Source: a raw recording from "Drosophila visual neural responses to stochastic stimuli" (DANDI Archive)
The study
The authors altered ion channel expression in single cell types of the Drosophila motion-detection circuit and asked how the timing of excitatory and inhibitory inputs sets the speed tuning of motion detection. Direction-selective T4 cells (light edges) receive excitation from Mi1 and Tm3 and inhibition from Mi4 and the amacrine cell CT1.

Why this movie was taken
It is one of many recordings of cell-type responses to stochastic visual stimuli, including flies with cacophony calcium channel RNAi in Mi4. This is a control female with no manipulation listed (Mi4_GC6f). Mi4 neurons in the optic lobe of a living fly are imaged by two-photon microscopy (930 nm) with GCaMP6f, which brightens as calcium rises. There is one grey fluorescence panel; the record does not name the layers or bright spots. The clip is an excerpt (raw frames 6517-7296 of 11577), 4 frames averaged into each, about 0.31 s apart, 0 to 59.69 s, assuming 13 Hz (the series header says 3 Hz, taken as an error). Stimulus content and times are not stored; stripes or uniform flicker are probably stray stimulus light. Frames appear already motion-corrected (possible black margins and jumps), with slight smoothing and fixed contrast. Scale and orientation are unknown. The clip was not chosen for its content and may be uneventful.

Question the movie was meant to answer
Does Mi4 calcium fluorescence change during a visual-stimulus session in a control fly, and if so where and with what time course?

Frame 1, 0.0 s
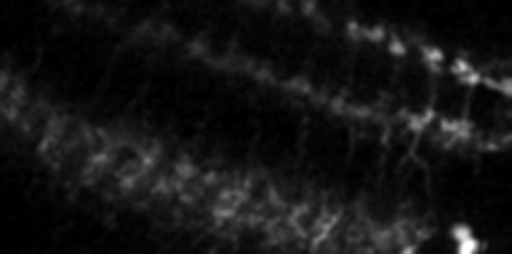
Mi4 neurons are columnar cells of the fly's medulla, repeated roughly once for each point in visual space. From other work, each sends one main neurite through the layers, with arbors in the distal medulla and near the proximal layer M10, where it releases GABA onto T4 dendrites. Mi4 is known to depolarise to light increments and respond in a relatively slow, sustained way. Its inhibition, offset in space from Mi1 and Tm3 excitation, helps make T4 direction-selective. Voltage-gated channels such as cacophony let depolarisation raise calcium, and GCaMP6f reports that rise, though more slowly than the voltage changes.

Here the array of Mi4 cells is cut lengthwise: a row of separate, bouton-like swellings joins a narrower arbor band through thin neurites, and finer branches run on toward a broad, mesh-like band. The repeated spacing of the swellings fits successive columns, but which band is M10 cannot be settled. The very bright paired body beside the broad band could be a soma or another strongly labelled structure.

The swellings and their nearby arbors outshine the rest on one side, which may mean higher calcium, more indicator or better focus. One frame gives only a baseline; later brightness changes must show whether these compartments respond.

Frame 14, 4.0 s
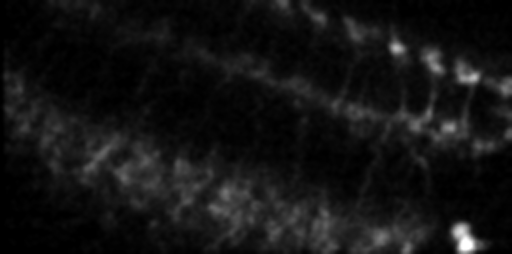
Mi4 fluorescence falls locally in this stretch: the middle-band arbors in the columns far from the bright swellings lose about a third of their signal over the first 3.4 s. The broad mesh loses only a few per cent, and the bright swellings and nearby arbors hold to within about 5%. The fading arbors keep their outlines, so calcium may be falling in those columns, perhaps as excitatory drive declines. A slight focus drift confined to that end could look similar.

At 4.0 s the brain has probably shifted within one sampling step, perhaps because the fly moved. The forked neurite below the middle band largely drops out, other neurites appear, several swellings change shape together, and a black margin marks the sideways correction. Calcium entry would brighten existing arbors rather than replace them, so this is a new slice through neighbouring Mi4 processes. It shows several neurites running from swellings to the middle band, supporting the columnar reading. The far middle-band arbors stay about as dim as just before, although the slice through them has changed.

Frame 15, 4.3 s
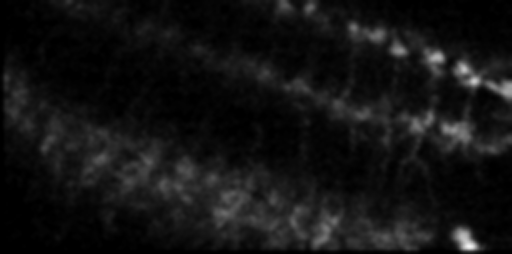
The brain has probably moved back most of the way toward its earlier position, so the shift at 4.0 s looks like a brief excursion lasting about one sampling step rather than a lasting change of plane. The forked neurite below the middle band, which had largely dropped out, is visible again. The vertical neurites linking the swellings to the band fade, and swellings in neighbouring columns change outline together, one becoming a clear pair.

GCaMP6f could dim this fast as calcium is cleared, but clearance would not reshape several Mi4 arbors and restore a missing branch at once. A short body or muscle movement, carrying different Mi4 processes through the focal plane, explains this better; the cause itself is not visible.

This softens the earlier caution: if the plane has truly returned, later brightness can again be compared with the opening baseline, leaving out 4.0 s. No Mi4 calcium response can be separated from the movement here.

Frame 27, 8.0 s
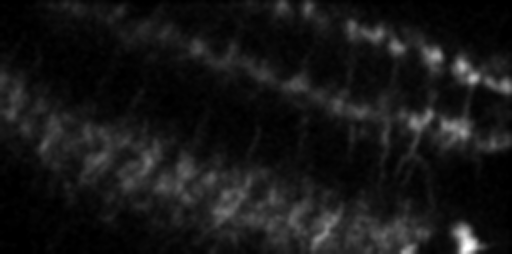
Mi4 fluorescence rises strongly in one part of the array: the far middle-band arbors brighten by about 80% between 4.3 and 5.8 s, then stay high to 8.0 s. The bright swellings and near arbors gain only about 5%, and the broad mesh changes little. The forked neurite is visible again, so the slice is close to the original one.

The far arbors brighten with their outlines preserved, which fits calcium rising in those Mi4 cells as they gain excitatory drive, and the spread over more than a second suits a slow, sustained response. Movement is still a rival explanation, because the rise follows the 4.0 s excursion directly and black margins return briefly near 6.2 to 6.8 s as the brain shifts sideways. Yet the excursion itself changed the slice far more than this without brightening these arbors, so simple defocus explains the rise poorly. Without stimulus times, the drive cannot be called visual.

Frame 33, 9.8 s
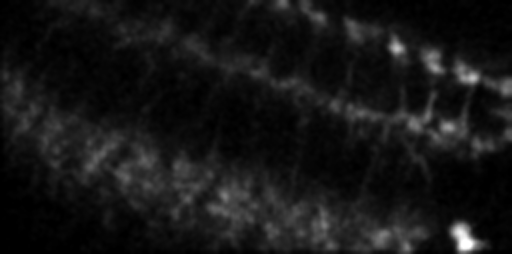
The far middle-band Mi4 arbors stay bright and gain a little more, peaking near 9.2 s at more than twice their level at 3.4 s, so calcium there probably remains raised for several seconds. This stretch is a fair test because the anatomy stays nearly still: the swellings, the near arbors and the forked neurite keep their outlines and relative brightness. A rise this local fits a group of columns sharing their drive, rather than light or indicator changing across the whole field.

At 9.8 s the brain probably shifts again within one sampling step. Several swellings change shape together, the fork loses one limb, and neurites between swellings and middle band sharpen in neighbouring columns. Calcium could brighten a neurite, but would not rearrange arbors and remove a branch simultaneously. The far arbors remain bright in this different slice, as they remained dim in the similar one at 4.0 s, so the slice does not by itself set their brightness. Whether the shift reverses as quickly is not yet known.

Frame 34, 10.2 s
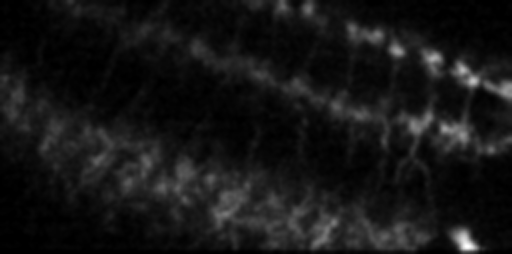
The brain has probably moved back most of the way within one sampling step, which answers the question left at 9.8 s: this excursion, like the one at 4.0 s, was brief. The forked neurite regains both limbs, while arbors in the neighbouring middle-band columns change outline together and the neurite above the fork loses contrast. Calcium clearance or entry could alter brightness this fast, but would not rearrange several Mi4 arbors and restore a limb at once.

The returned plane also shows the wiring more clearly. A neurite descends from the swelling row into a middle-band arbor, and the fork's stem leaves that same arbor before splitting toward the broad band. This is probably one Mi4 cell crossing the layers, although overlapping neighbours could look continuous. Its two limbs would give that column more than one route into the broad mesh.

No calcium rise shared along this path or across a layer stands out from the movement.

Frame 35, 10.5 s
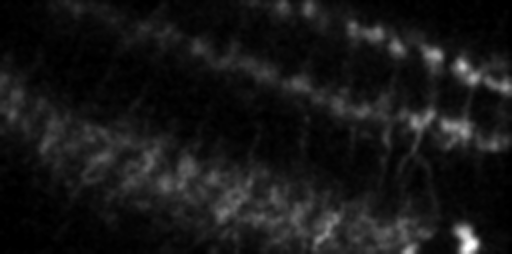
The brain is probably still settling after the 9.8 s excursion, so the return takes at least one more sampling step, and Mi4 calcium shows no separable response. Several swellings become rounder or change outline together, the outermost one shrinks and dims, and the bright body beside the broad band extends while the second bright spot reappears at the lower edge of the view. Calcium clearance could dim one swelling in 0.3 s, but it would not also reshape its neighbours and bring in another structure.

This slice resolves the arbor above the fork into two arms that converge on the fork's stem. One arm points up toward the swelling row, but the neurite above it is now only a faint, diffuse streak. The stem's link to this arbor therefore holds up across both planes, while its continuity with the swelling above remains probable rather than shown.

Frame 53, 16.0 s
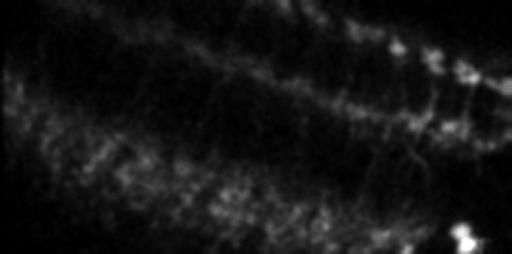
The far middle-band Mi4 arbors fade again, losing nearly 40% between 10.5 and 15.1 s with a partial rebound near 12.3 to 13.8 s, so calcium in those columns has probably fallen back toward its low at 3.4 s. The swellings, near arbors and both limbs of the fork persist and dim by only a few per cent, so the change remains local. From about 10.8 to 12.3 s the brain sits displaced and part of the far end is cut off at the edge of the view, so the dip within that period is uncertain; the later fall is not affected. The endmost swelling looks larger and brighter from 13.2 s because more of it has moved into view.

By 15.1 s the neurite above the fork sharpens from its swelling down to the arbor, while the stem and both limbs remain visible. Seeing the whole path in one plane strengthens the case for one Mi4 cell crossing the layers, although overlapping neighbours remain possible.

The far arbors begin to brighten again from 15.4 s. At 16.0 s the brain has probably shifted once more: the fork loses one limb and most of its stem, and the swelling above becomes two-lobed, much as at 9.8 s.

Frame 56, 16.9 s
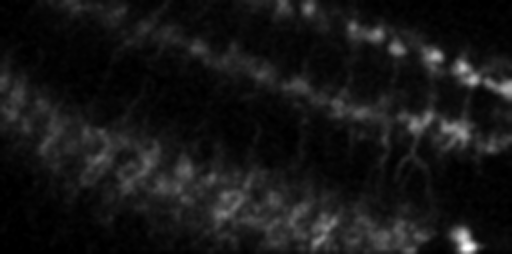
The far middle-band Mi4 arbors keep brightening, by about 30% over 0.9 s, so a second rise of calcium is probably under way in those columns. It had begun just before the shift at 16.0 s and continues while the slice changes back, so it does not depend on one particular slice.

The brain settles over about 0.6 s, more gradually than after 4.0 s. At 16.3 s the fork's missing limb is only a faint trace; by 16.6 s its stem and both limbs are sharp, and they remain so at 16.9 s. Meanwhile the swelling above loses its two-lobed shape and the arbor in the next column spreads into finger-like branches. Calcium entry could brighten the stem, but would not reshape neighbouring Mi4 arbors in step with it.

The neurite above the fork fades as the stem sharpens. Calcium could in principle fall in one segment and rise in the next, but a Mi4 process running obliquely through the focal plane explains this trade-off more simply. A third, fainter branch may lie beside one limb, perhaps from a neighbouring cell.

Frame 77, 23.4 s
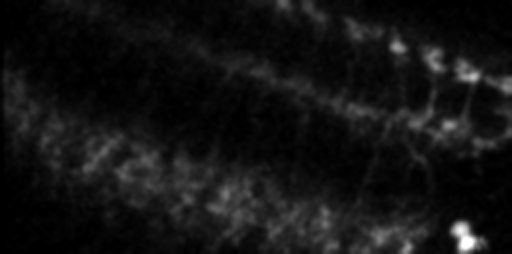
The far middle-band Mi4 arbors complete a second cycle: they reach a peak near 19.1 s and then lose more than half of their fluorescence by 22.8 s. The broad mesh in the same region dims by about 15%, while the bright swellings and the arbors near the fork lose only about 5%. The main arbors and both fork limbs hold their outlines, and the faded far arbors keep the same pattern of bright and dim spots, so calcium is probably falling in those columns as their drive weakens. GCaMP6f itself can dim faster than this, so the pace likely reflects the input or the cells. A small tilt on that side could still contribute.

By 23.4 s the brain has probably shifted again, as at 9.8 and 16.0 s: the fork loses most of its stem and one limb, and the swelling above becomes two-lobed. The neurite between that swelling and its arbor is now sharp and continuous, which strengthens the one-cell reading. The far arbors stay dim through this change of slice.

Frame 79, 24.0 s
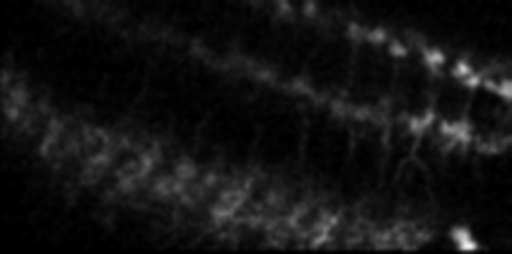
The brain probably settles back over about 0.6 s, so this excursion reverses like the earlier ones, at a pace close to that of the return at 16.3 to 16.6 s. At 23.7 s the fork's stem emerges from its middle-band arbor while the neurite above is still sharp; by 24.0 s both limbs are distinct and that neurite has faded. Seeing the two segments together at 23.7 s fits one Mi4 cell, but four averaged raw frames could also blend two planes during the movement.

The returned slice shows thin processes leaving the middle band toward the broad mesh in several columns, so this descending path probably repeats across the Mi4 array, not just at the fork. One elongated swelling also resolves into separate boutons, in step with the other shape changes.

The middle-band arbors far from the fork stay at their low before, during and after the shift. Their brightness therefore does not follow the slice, which favours a real calcium fall since 19.1 s over a focus change. No separable calcium rise appears.

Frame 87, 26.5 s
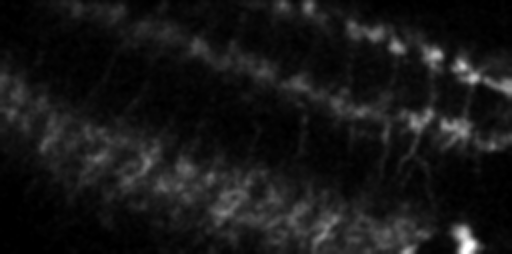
The far middle-band Mi4 arbors double in brightness between 24.0 and 26.5 s, a third rise of the same kind, so calcium is probably rising again in those columns. The increase starts by about 24.3 to 24.9 s, slows at 25.5 to 26.2 s and takes its last large step at 26.5 s, while the swellings and arbors near the fork gain only a few per cent. The arbors brighten within their existing outlines, which fits renewed excitatory drive better than tissue tilting into focus, although the rise again coincides with movement and an optical share cannot be excluded.

That movement, a second brief displacement soon after the one at 23.4 s, occurs at 24.9 to 25.2 s. Black margins open at two edges, swellings in several columns stretch together, and the fork smears as if averaging blended different positions. The swellings regain their outlines by 25.2 s and the fork by 25.5 s, too coordinated a change in shape for calcium alone. A body movement and the Mi4 rise may share a trigger, such as a stimulus or a bout of arousal, but the frames cannot show one.

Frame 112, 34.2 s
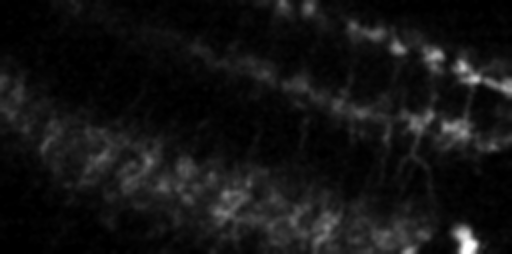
Mi4 fluorescence falls gradually in the middle-band arbors far from the fork, repeating the dimming of 19.1 to 22.8 s. They lose about 60% between 27.1 and 34.2 s, with a clear loss already by 28.9 s, and the farthest arbors end barely distinguishable. The broad mesh in those columns dims by about 13%, while the bright swellings and the arbors around the fork lose only about 5%, so bleaching or a uniform loss of signal explains this poorly.

GCaMP6f normally dims within about a second once calcium is cleared, so a decline over several seconds would need excitatory drive to fade slowly in those columns. That is now the likelier reading: the anatomy stays very still for these seven seconds, the loops of the mesh beside the fading arbors keep their outlines, and the arbors themselves dim in proportion rather than blurring or being replaced. One thin neurite in the far columns fades with the arbors while its neighbour holds, as expected if Mi4 cells differ in drive. A small, uneven tilt could still add to the fall.

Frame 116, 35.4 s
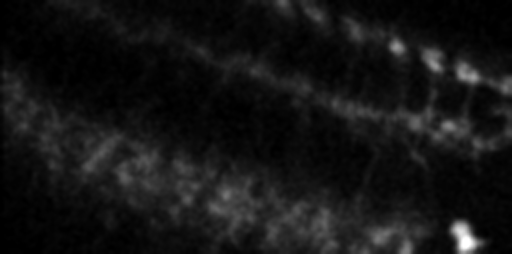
The brain has probably shifted again between 35.1 and 35.4 s. The fork loses most of its stem and one limb, a descending process appears in a neighbouring column, and the swellings change shape together. The loops of the broad mesh also blur, so this slice cuts the arbors differently.

A smaller displacement probably comes first: at 34.8 s the neurite above the fork sharpens while the fork softens, and by 35.1 s the fork has partly recovered.

The far middle-band Mi4 arbors stay at their low through 35.1 s, then brighten by about 30% in the same step that dims the arbors near the fork and the outermost swelling. This single frame cannot separate calcium from the changed slice. The similar slices at 4.0 and 23.4 s, however, left those arbors as dim as before, so renewed drive raising calcium in the far columns is at least as plausible as an optical effect, and may coincide with the movement.

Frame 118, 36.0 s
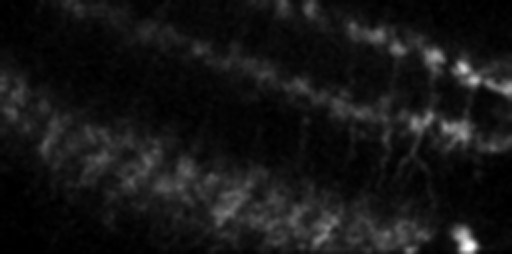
The far middle-band Mi4 arbors brighten by a further 40% while the brain settles back over about 0.6 s, so their rise outlasts the movement and is probably calcium entering as drive returns to those columns. A purely optical gain should have reversed when the slice did.

At 35.7 s, neurites between the swellings and middle-band arbors are sharper in neighbouring columns while only one fork limb is traceable. By 36.0 s the fork has its stem and both limbs, as swellings and arbors change outline together. Calcium entry could brighten these processes, but would not reshape several columns at once.

This slice adds useful anatomy. The neurite above the fork stays visible with the stem below, and in the next column a thin process can be followed from its swelling, through the middle band, toward the broad mesh. Probably each is one Mi4 cell crossing the layers. A changed tilt at the far end is not excluded, but the fork's visibility does not predict how bright the far arbors are.

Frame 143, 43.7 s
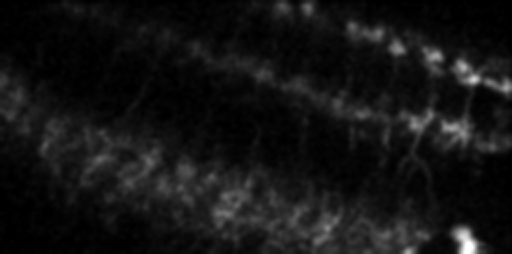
The far middle-band Mi4 arbors go through another full swing: they brighten further to a peak near 39.7 s, then lose about half of that signal by 43.7 s. The broad mesh weakens more mildly, while the bright swellings, the arbors near the fork and both fork limbs stay within several per cent. Calcium in the far columns is therefore probably rising and falling again.

A rhythm is emerging, with peaks near 9, 19, 27 and 40 s, roughly ten seconds apart on average, and most rises begin close to a brief movement of the brain. A recurring stimulus could excite these columns and startle the fly, or movement-linked arousal could raise Mi4 calcium; both are guesses. Arousal alone would not obviously spare the near columns, whereas a local visual input would.

In the far columns, thin oblique neurites between middle band and mesh, scarcely visible at 36.0 s, appear by 37.2 s, and one is still sharp at 43.7 s as the arbors above it fade. It may belong to a cell that is not losing calcium, or the slice there may have moved slightly. The arbors keep their pattern as they dim, so a slice change is unlikely to be the whole cause.

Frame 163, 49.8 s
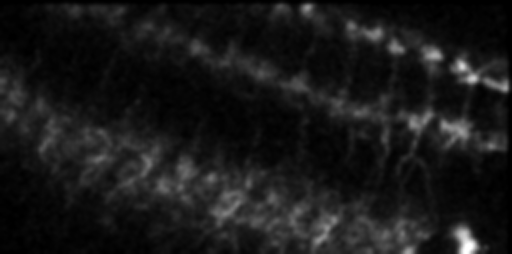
The far middle-band Mi4 arbors regain their fluorescence after a low near 44.6 s, doubling by about 47.1 s, flickering, and peaking at 49.8 s. This is another rise confined mainly to those columns, since the near swellings and arbors change by less than about a tenth apart from brief dips during movement. Renewed excitatory drive raising calcium is the likelier cause, because the arbors brighten within their existing outlines. Different oblique neurites appear there at 46.8 and 48.9 s, so a small change of slice may contribute.

A brief brain shift occurs at 44.9 s, as the recovery begins: one limb of the fork fades, the swelling above becomes two-lobed, and the mesh is cut differently. It settles by about 45.5 s, while the far arbors go on brightening for seconds. The link between movement and the start of these rises therefore holds once more, without showing which causes which.

By 49.8 s a small sideways shift accompanies a thin process beside the brightest swellings. In the column next to the fork, a neurite now runs from its swelling through the middle band toward the mesh, again fitting one Mi4 cell crossing the layers.

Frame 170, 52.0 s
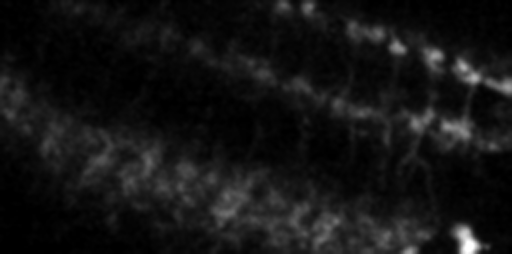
The far middle-band Mi4 arbors lose about 45% of their fluorescence between 49.8 and 52.0 s, as after the earlier peaks, so calcium in those columns is probably falling again. The broad mesh beside them dims by less than a tenth, and the near swellings and both fork limbs persist, so the loss is local and no compartment shows a clear calcium rise.

The brain also drifts slightly, undoing by about 51 s the small sideways shift seen at 49.8 s. The thin process beside the brightest swellings fades, and the neurite in the column next to the fork can no longer be followed far toward the mesh, while the link from the brightest swellings to their arbor stays clear. These changes mean that some processes have left the focal plane. They do not account for the far arbors, because the texture of the mesh in the same slice is not consistently softened, and the arbors keep dimming after the shift has been undone. A small optical share in the loss remains possible.

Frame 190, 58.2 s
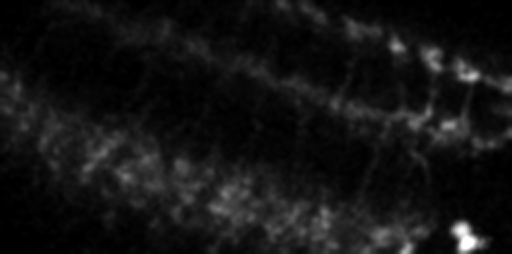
The far middle-band Mi4 arbors reach another low at 54.5 to 55.1 s and then regain about 40% by 57.2 s, a slower start than the earlier rises, so calcium there is probably climbing again. The near swellings, their arbors and the fork hold their relative brightness to within several per cent, which excludes a large, sustained response in those columns. The mesh keeps its texture throughout, so its focus does not track the far arbors.

A small excursion interrupts this stretch at 52.9 s: one limb of the fork weakens and the mesh is cut slightly differently, with recovery by about 53.5 s. The far arbors neither brighten nor dim clearly with it, so a movement is not always followed at once by a rise.

Between 57.8 and 58.2 s the brain has probably shifted again, and more strongly. The fork loses most of its stem and one limb as the neurite above sharpens, and a long oblique process appears in the next column toward the mesh. The far arbors gain only about a tenth in this step. Calcium entry could brighten them, but would not rearrange neighbouring Mi4 processes.

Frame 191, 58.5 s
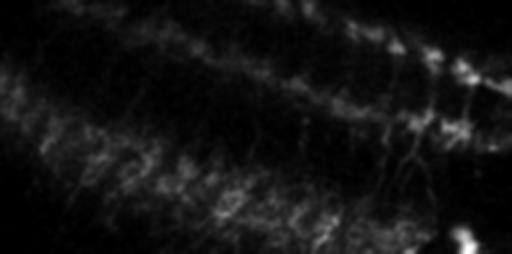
The brain probably settles most of the way back within one sampling step, so this excursion reverses like the earlier ones and faster than the 0.6 s returns. The fork regains its stem and both limbs, the arbor beneath the brightest swellings changes from a compact spot into finger-like branches, and the mesh loops sharpen. Calcium entry could brighten these Mi4 processes, but would not redraw several columns together in 0.3 s.

The neurite above the fork fades but stays traceable to the arbor from which the stem leaves, again fitting one Mi4 cell crossing the layers. The third, fainter branch suspected at 16.9 s is visible between the two limbs, though its parent cell is still unclear. In the next column, a separate process descends from the middle band toward the mesh.

The far middle-band arbors brighten by almost a fifth as the slice returns, much as they went on rising after 35.4 s. Their brightness again does not follow the fork's focus, so calcium is probably still rising in those columns, although a single step with movement in it cannot prove this.

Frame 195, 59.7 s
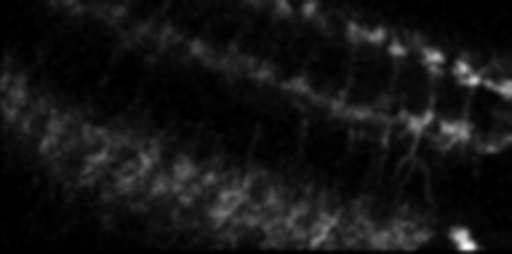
The far middle-band Mi4 arbors gain about another tenth by 58.8 s and then hold, ending at about twice their level near 55 s, so calcium in those columns probably stays raised as the movie stops. The near swellings, their middle-band arbors and the fork keep nearly the same relative brightness.

The brain probably drifts slightly as it finishes settling. The fork and mesh loops soften at 58.8 to 59.1 s; the fork's stem and limbs then sharpen by 59.7 s, with a black margin opening at the lower edge of the view. The thin process beside the brightest swellings returns from 59.4 s, as at 49.8 s, and a neurite two columns from the fork now links its swelling to the middle band, extending the columnar pattern. Calcium entry alone would not produce these mixed changes.

Over the minute, the near Mi4 columns give no clear large, sustained response. The far columns swing about twofold roughly every ten seconds, keeping their outlines, which favours slow calcium changes over tilt. Without stimulus times these cannot be tied to visual drive.

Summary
Mi4 cells form a columnar array across the medulla. From other work, they depolarise to light increments, stain for a GABA-making enzyme and contact the base of T4 dendrites (PMC5435463), and calcium entry through voltage-gated channels brightens GCaMP6f. Here, swellings in successive columns connect through thin neurites to middle-band arbors, from which finer processes descend toward a broad mesh. This probably shows single Mi4 cells crossing the layers, although which band is M10 remains unknown.

The far middle-band arbors swing about twofold, roughly every ten seconds: bright near 9, 19, 27, 40 and 50 s, dim near 3, 15, 23, 34, 45 and 55 s, and bright again at the end. The near swellings, their arbors and the fork stay within about a tenth when the anatomy holds still. The brain shifts briefly at 4.0, 9.8, 16.0, 23.4, 24.9, 35.4, 44.9 and 58.2 s, and weakly at 52.9 s, reshaping many arbors together before settling within about 0.3–0.6 s or slightly longer.

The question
Yes, Mi4 fluorescence changes, mainly in the middle-band arbors of the far columns. They rise over about 2 to 5 s and fall over about 3 to 7 s, by a factor of about two. The mesh in the same columns varies by about 15%, and the near columns by roughly 5 to 10%. The cause is probably calcium. The far arbors keep their pattern of bright and dim spots as they fade and recover, and the excursions, which change the slice much more, leave them nearly as dim or bright as they were (4.0, 9.8 and 23.4 s). A small slow drift of the slice accompanies the cycle, so some optical share cannot be excluded. Small or fast responses could be lost in averaging and slow indicator kinetics. Without stimulus times, visual drive can be neither shown nor ruled out.

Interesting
1. The ten-second rhythm is local and fairly regular. Another control fly and a fly with cacophony RNAi in Mi4, from the same dataset, also show fluctuations of roughly ten seconds in some of their arbors; two other controls show no dominant rhythm of this kind, and in a fourth it is weak. A repeating element of the stimulus or a slow state rhythm could explain this; confidence in calcium is moderate, and in either trigger low. Logged stimuli and a calcium-insensitive red marker would separate them.

2. Most rises in the far arbors begin within about a second or two of a brief tissue shift (4.0, 16.0, 24.9, 35.4, 44.9 and 58.2 s), though sometimes slightly before it, and the shifts at 9.8 and 52.9 s are not followed at once by a rise. Movement and Mi4 activity might share a trigger, such as arousal or a stimulus event; this is speculation. Filming the fly while imaging would test it.

3. A descending process forks below the middle band, and a third, fainter branch sometimes appears between its limbs. One Mi4 cell might reach the broad mesh by more than one route, or neighbouring cells might overlap. The fork is clear, but its single-cell origin is only moderately likely. Sparse labelling or electron-microscopy reconstruction would test this.

